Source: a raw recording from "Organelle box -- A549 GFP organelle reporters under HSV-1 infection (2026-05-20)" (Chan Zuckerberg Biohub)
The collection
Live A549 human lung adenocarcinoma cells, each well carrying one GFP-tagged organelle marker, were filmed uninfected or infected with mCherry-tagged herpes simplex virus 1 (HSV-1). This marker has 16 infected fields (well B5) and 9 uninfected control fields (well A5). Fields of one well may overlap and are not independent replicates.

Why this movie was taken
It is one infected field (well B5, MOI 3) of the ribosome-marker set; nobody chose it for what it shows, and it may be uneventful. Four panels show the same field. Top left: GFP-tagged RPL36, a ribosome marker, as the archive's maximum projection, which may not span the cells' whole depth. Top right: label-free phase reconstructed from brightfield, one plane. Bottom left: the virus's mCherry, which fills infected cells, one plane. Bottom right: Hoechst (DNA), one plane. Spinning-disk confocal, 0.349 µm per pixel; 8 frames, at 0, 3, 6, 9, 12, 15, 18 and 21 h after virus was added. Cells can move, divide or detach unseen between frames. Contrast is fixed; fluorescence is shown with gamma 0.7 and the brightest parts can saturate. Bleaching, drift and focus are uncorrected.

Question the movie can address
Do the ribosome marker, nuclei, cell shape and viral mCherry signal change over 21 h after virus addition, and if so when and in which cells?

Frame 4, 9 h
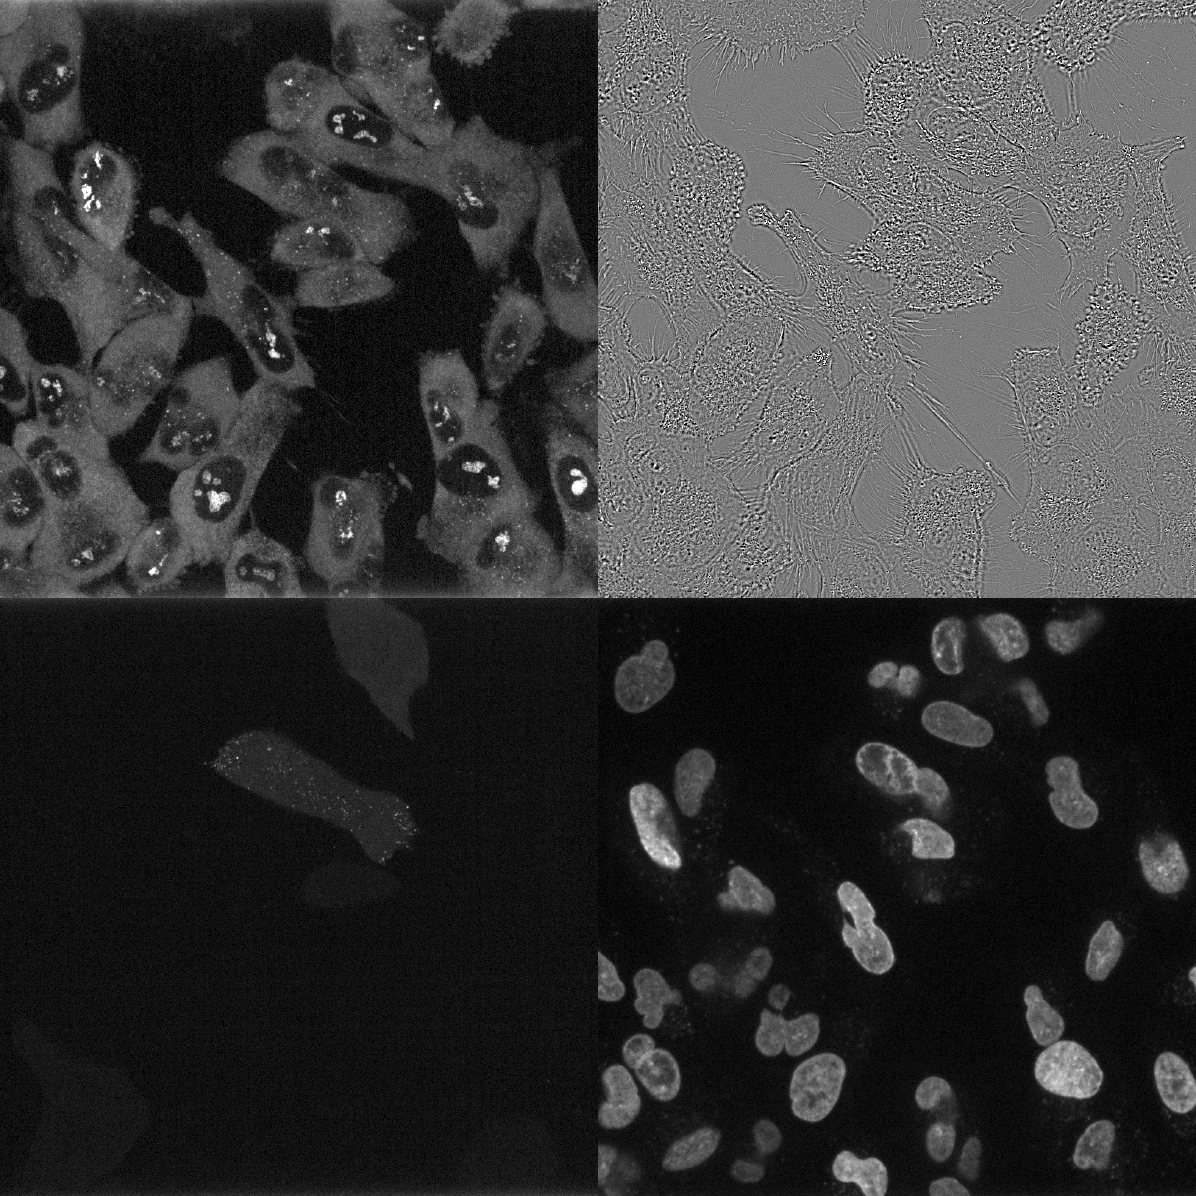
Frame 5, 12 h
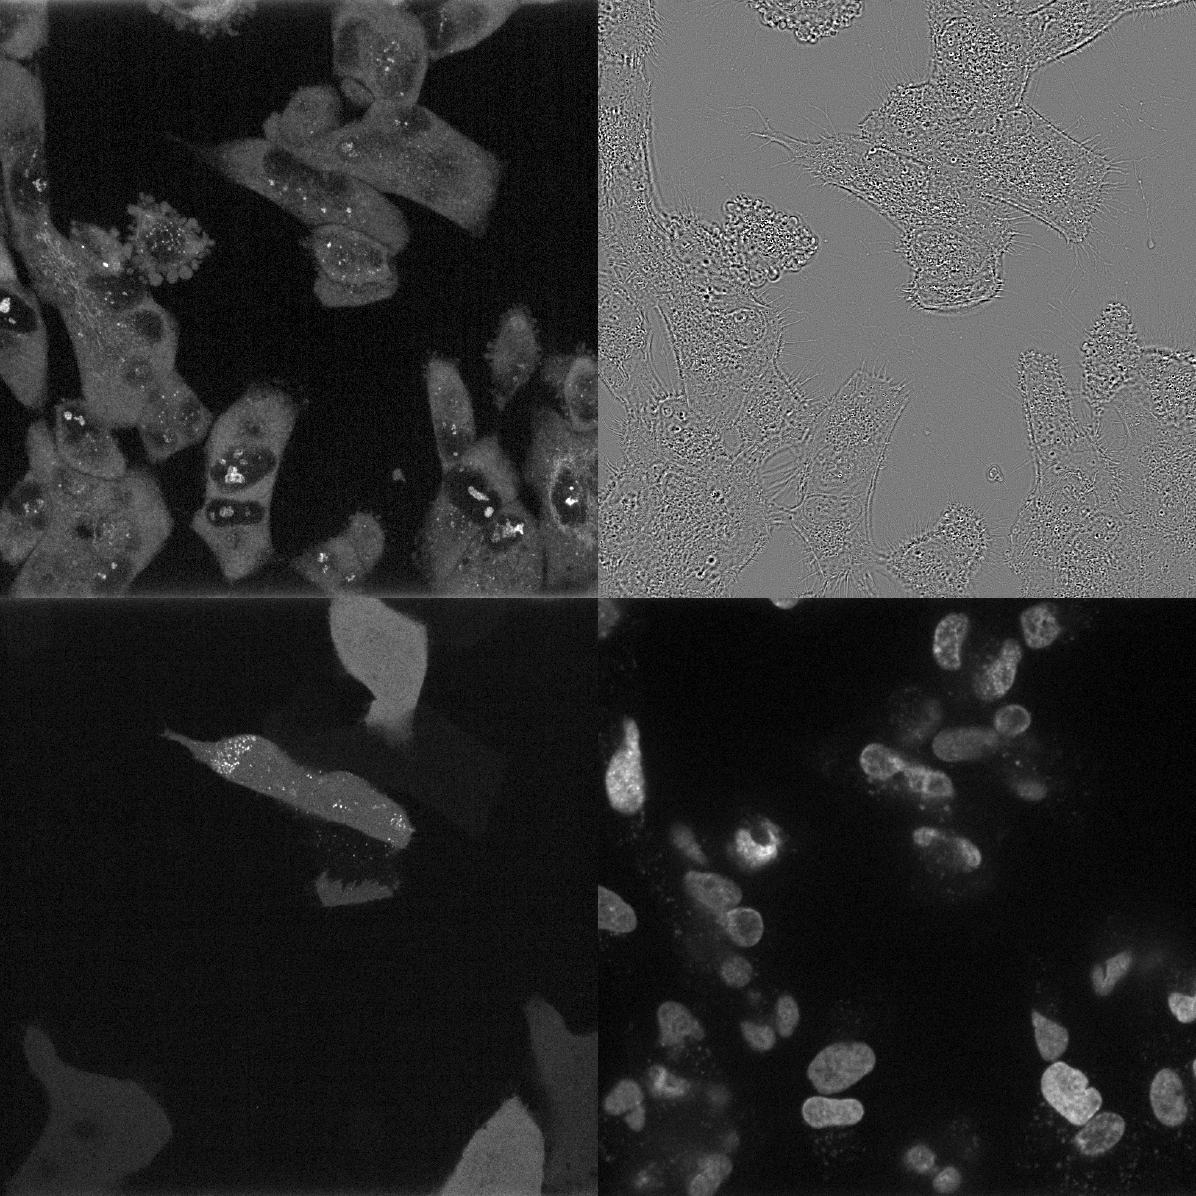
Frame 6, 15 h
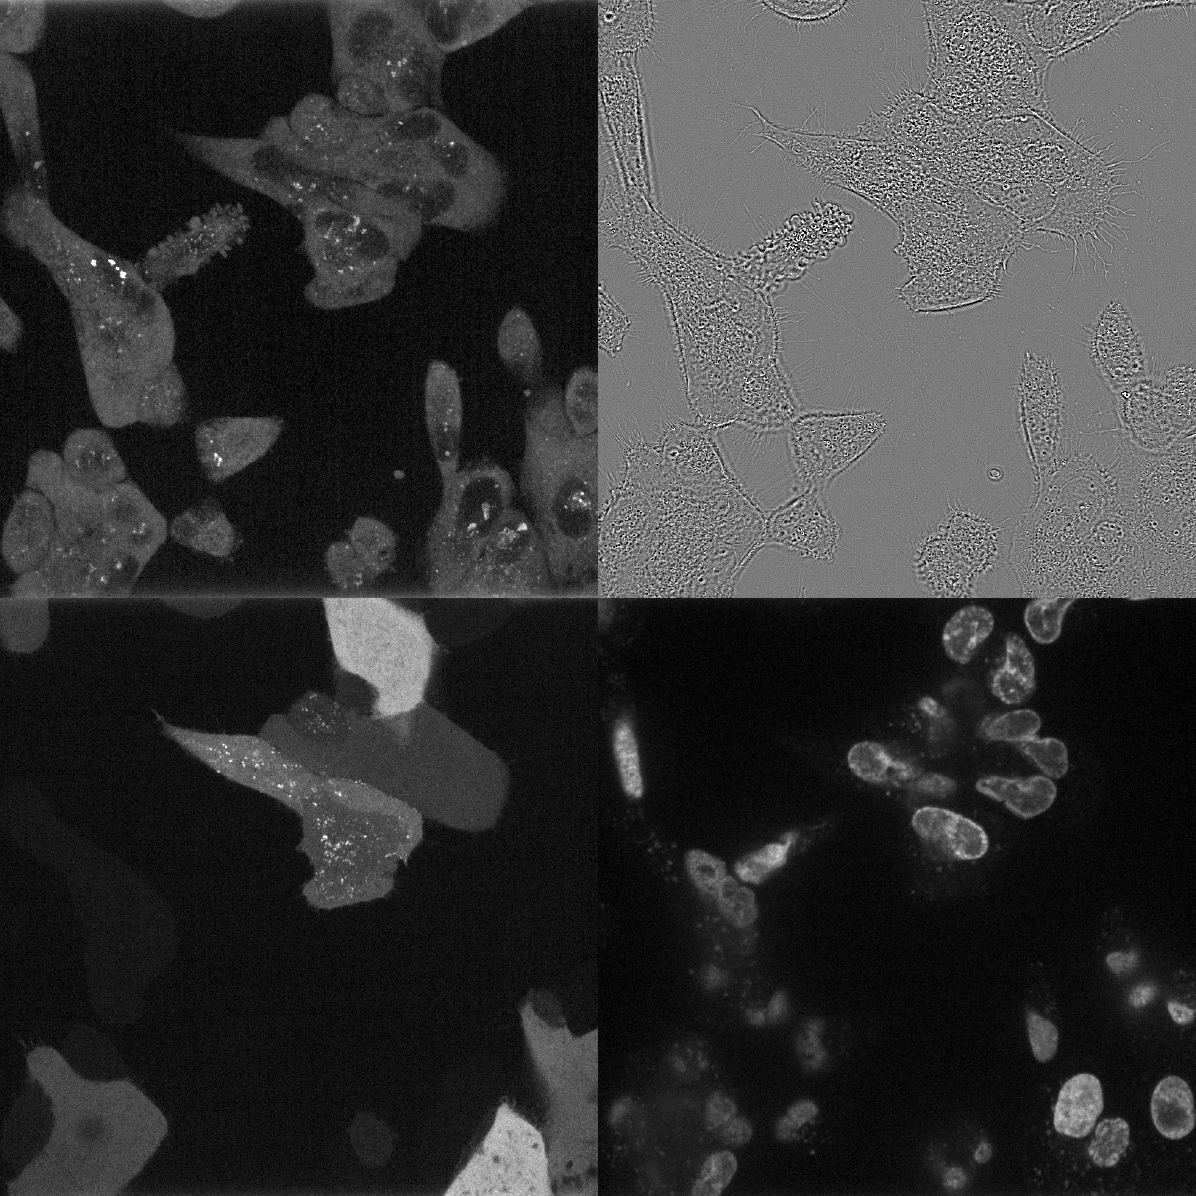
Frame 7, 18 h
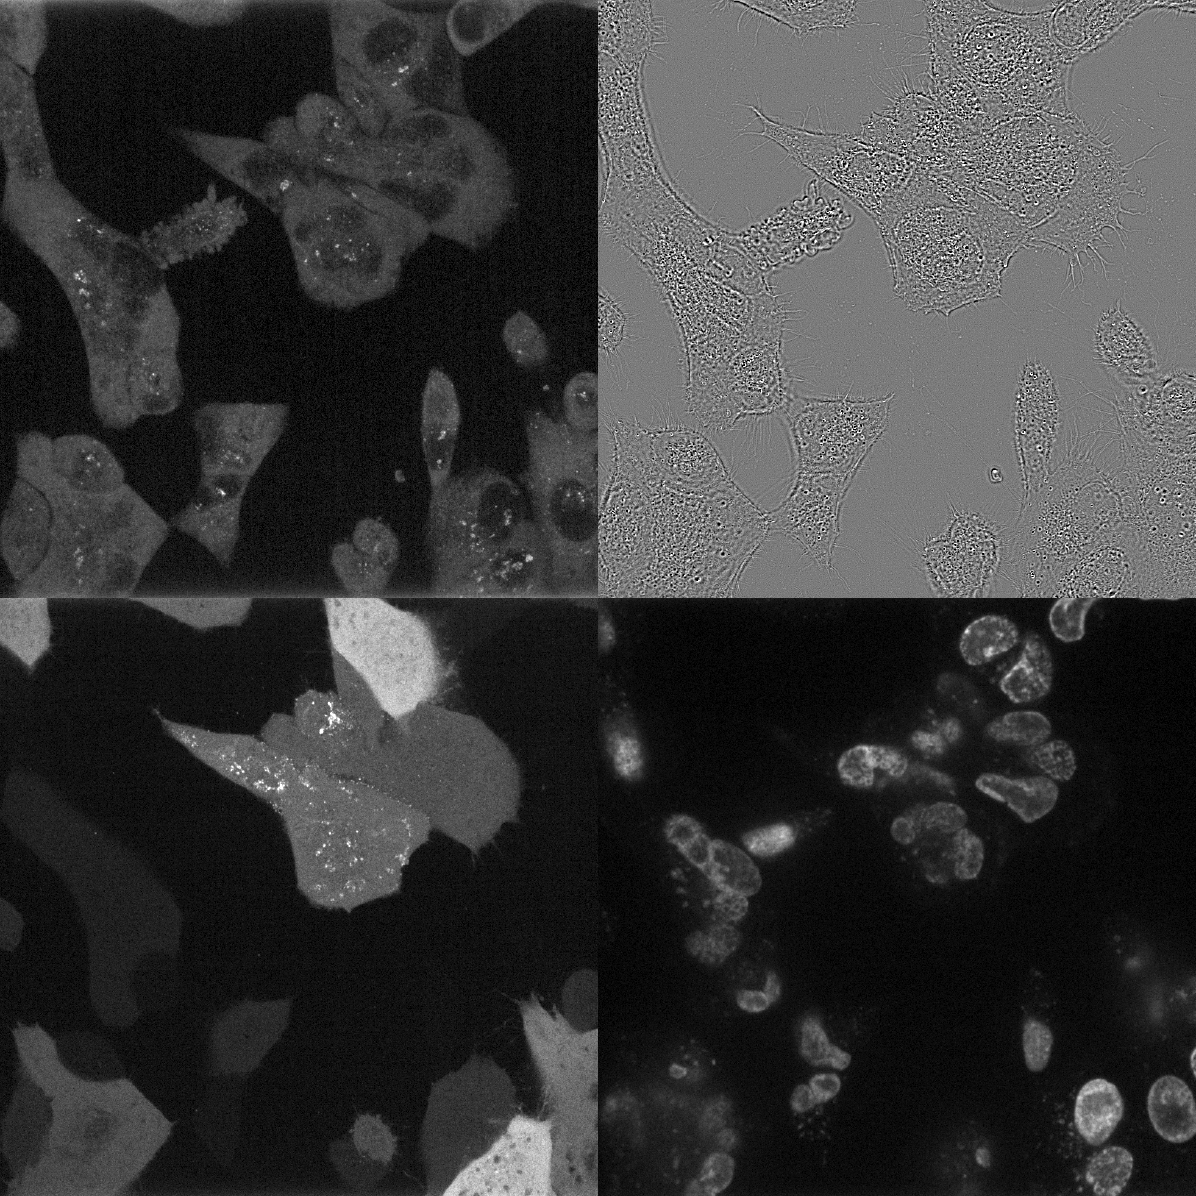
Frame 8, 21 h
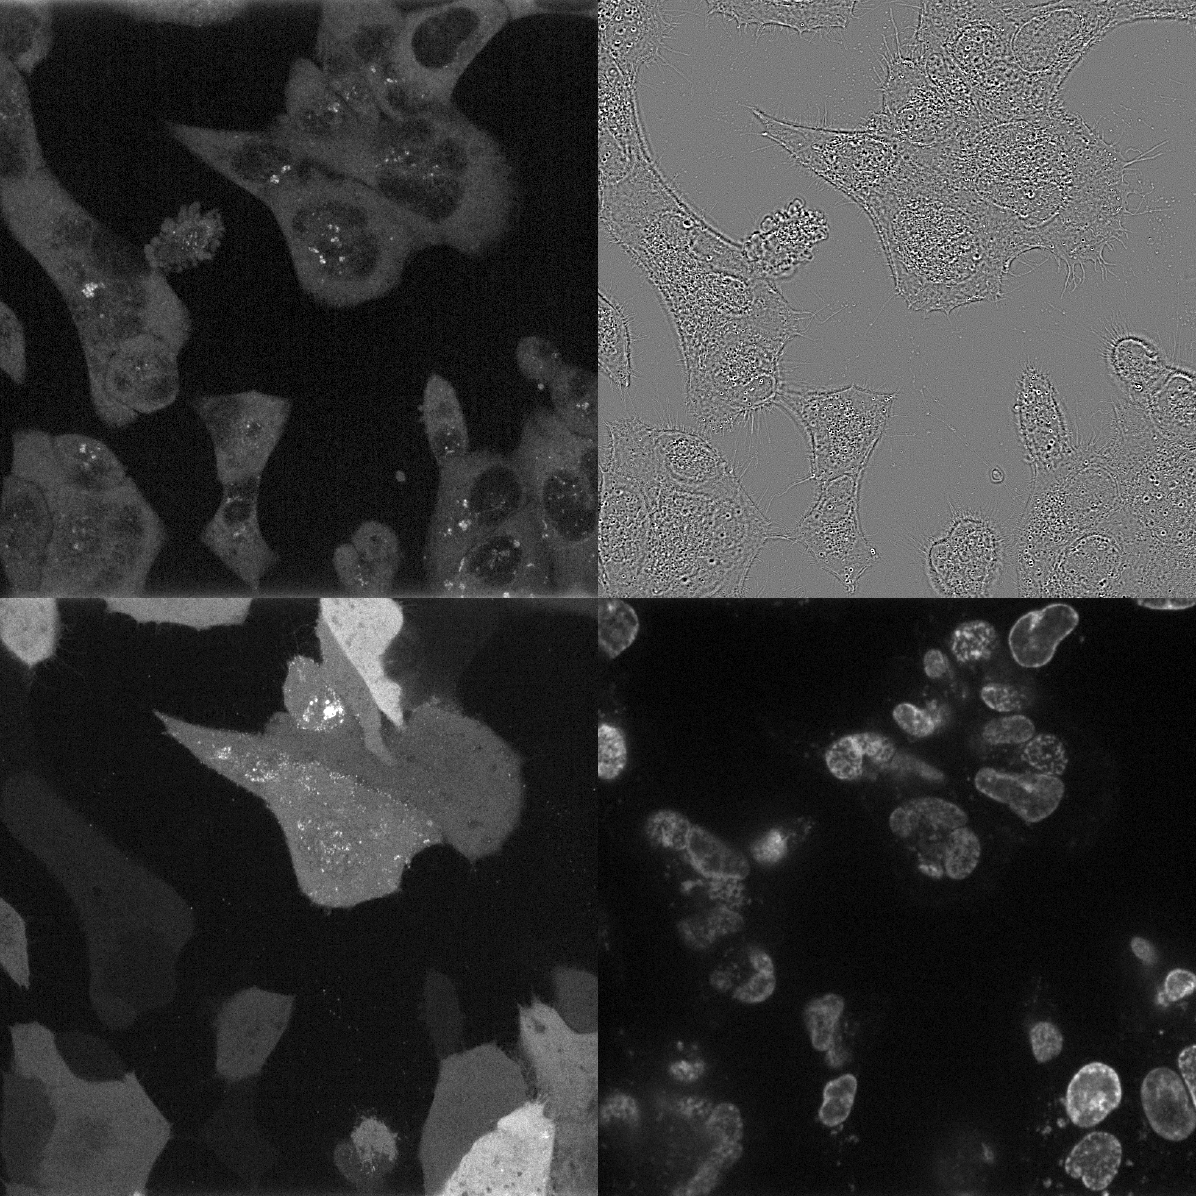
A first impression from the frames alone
Differently remodelled nuclei appear to share one cytoplasm. Seen: at 18-21 h the broad, evenly mCherry-filled cell holds smooth nuclei with a sharp Hoechst rim beside at least one nucleus whose DNA looks like a coarse speckled net. The left-hand body also mixes rimmed, lobed and mottled nuclei. At 15 h most visible nuclei of the broad cell looked rimmed. Inference: if the cytoplasm is truly shared, cytoplasmic viral proteins should be too, so the differences may come from each nucleus's own history: how many viral genomes it received, when, or whether it received any and is only responding to imported viral proteins. The main alternative is optical: a single plane grazing the top of a nucleus with marginated chromatin would also look like a net.

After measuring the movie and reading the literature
Mixed-looking nuclei in one infected cell, cause unresolved
In a few herpesvirus-infected lung cells, nuclei that seem to share one cytoplasm look rimmed or net-like side by side, but the DNA was imaged in only one optical slice, so a slicing effect cannot be told from real differences between the nuclei.

The needed test cannot be run: Hoechst was recorded in one plane, so nobody can see whether the net-like nuclei are rimmed at mid-height. The substitute test I could run did not support my preferred answer.

What is seen: HSV-1 pushes host chromatin to the nuclear edge. In one broad cell of the main movie, 1 of 3 main nuclei goes from rimmed at 15 h (rim/core 1.82) to a coarse net at 18 and 21 h (core texture 0.166, 0.290, 0.345), while the lower one changes little (0.180, 0.184, 0.218). mCherry shows no step between these two nuclei, but steps sharply to neighbouring cells, so a shared cytoplasm is likely; no membrane was imaged. In the left-hand body, one rimmed, lobed nucleus lies in a dimmer patch and is probably another cell. Similar mixed pairs are visible in 2 of 3 other infected movies, all from the same well.

What could cause it is untested. The single slice could itself produce the pattern: published tomography shows that the peripheral chromatin is full of gaps late in infection (PMC5378911), and such a shell cut near its top or bottom should look like a net. In field_B_5_0, 2 of 4 hand-followed net-like nuclei lost and regained their rim while their section shrank and grew again, and rims dipped at 18 h in the main movie (0.46, 0.14, 0.53 of 13, 14, 17 nuclei). That favours slicing.

Several measurements go the other way. Across 71 automatic links in 4 infected fields, rim change did not follow section area in any field, and in the main movie rim and texture rose together, opposite to prediction. Only 2 of 13 automatically followed nuclei lost and regained rim. The main net-like nucleus did not shrink at 18 h, and at 21 h it was netty and partly rimmed together. The field_B_5_12 one stayed rimless for 6 h. One of the two reversing nuclei did not gain texture. The tracker is rough and missed the hand-followed nuclei, so this weakens the optical account rather than refuting it.

I put slicing at about 50%, timed shell break-up at 22% and lasting per-nucleus history at 20%. Mitosis is unlikely: a control nucleus had the same net, but for one frame only. New, if real, would be nuclei of one HSV-1 cytoplasm remodelling independently; I found no paper comparing them. Hoechst z-stacks with genome labelling would decide.

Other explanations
1. Lasting differences between nuclei in one cytoplasm from their own infection history (first reader), about 20%. For: the main net persists at 18 and 21 h; the field_B_5_12 net-like nucleus stays rimless 15-21 h beside one with rim/core 2.11 and 1.77 at 18 and 21 h in continuous mCherry. Against: 2 of 4 hand-followed nuclei regain a rim. Needed test, viral genomes or replication compartments per nucleus: cannot be run here.
2. Shell breaking into clumps with time, reached at different times by different nuclei, about 22%. For: median core CV is higher at 21 h than at 15 h in 4 of 4 infected fields (0.145 to 0.206, 0.183 to 0.251, 0.175 to 0.203, 0.177 to 0.210) and flat in the control (0.155 at both); CV and rim rise together in the main movie, though they also do so in the control (rho 0.37, p 0.006). Against: the regained rims.
3. Mitosis-like or premature condensation, about 5%. For: the control nucleus at 15 h has nearly the same net (CV 0.292 against 0.287, similar autocorrelation). Against: that net is absent in the next frame, while the main one persists two frames and was rimmed before.
4. Overlapping separate cells, about 3% for the broad cell's right and lower nuclei; probable for the (160,380) nucleus of the left body.

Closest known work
Nearest: PMC5378911 (opened at passages). Soft X-ray tomography and confocal show gaps and channels through marginalized chromatin in HSV-1 infected nuclei, 24.7% against 7.5% low-density surface. Same: a perforated peripheral shell late in infection. Differs, and left as new: comparing nuclei that seem to share one cytoplasm, followed in time. Figures not seen.
PMC6832731 (opened at passages): stepwise marginalization and smoothening of chromatin; does not compare nuclei of one cell in the passages read.
PMC8673650 (opened at passages): live Hoechst-stained infected nuclei; notes cell-to-cell asynchrony even at high MOI.
PMC13757682 (opened at passages): review of marginalization and interchromatin channels.
PMC5962101 (opened at passages): HSV-1 cell fusion; nuclei in syncytia counted, chromatin state not compared in the passages read.
PMC5671993, PMC5138200 (not opened): onset time and number of genomes expressed vary between cells.

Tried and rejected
First automatic watershed of the broad-cell nuclei mis-split at 21 h (81 and 618 um2); replaced by hand outlines. Along-rim CV did not separate the hypotheses, because edge-on rims average over depth. Whole-frame Hoechst sharpness gave no clear focus jump. Automated rim/area/texture tracking was run to test the optical reading and did not support it, so I withdrew the stronger claim that the net is an optical artefact. Four of five allowed other movies were opened.

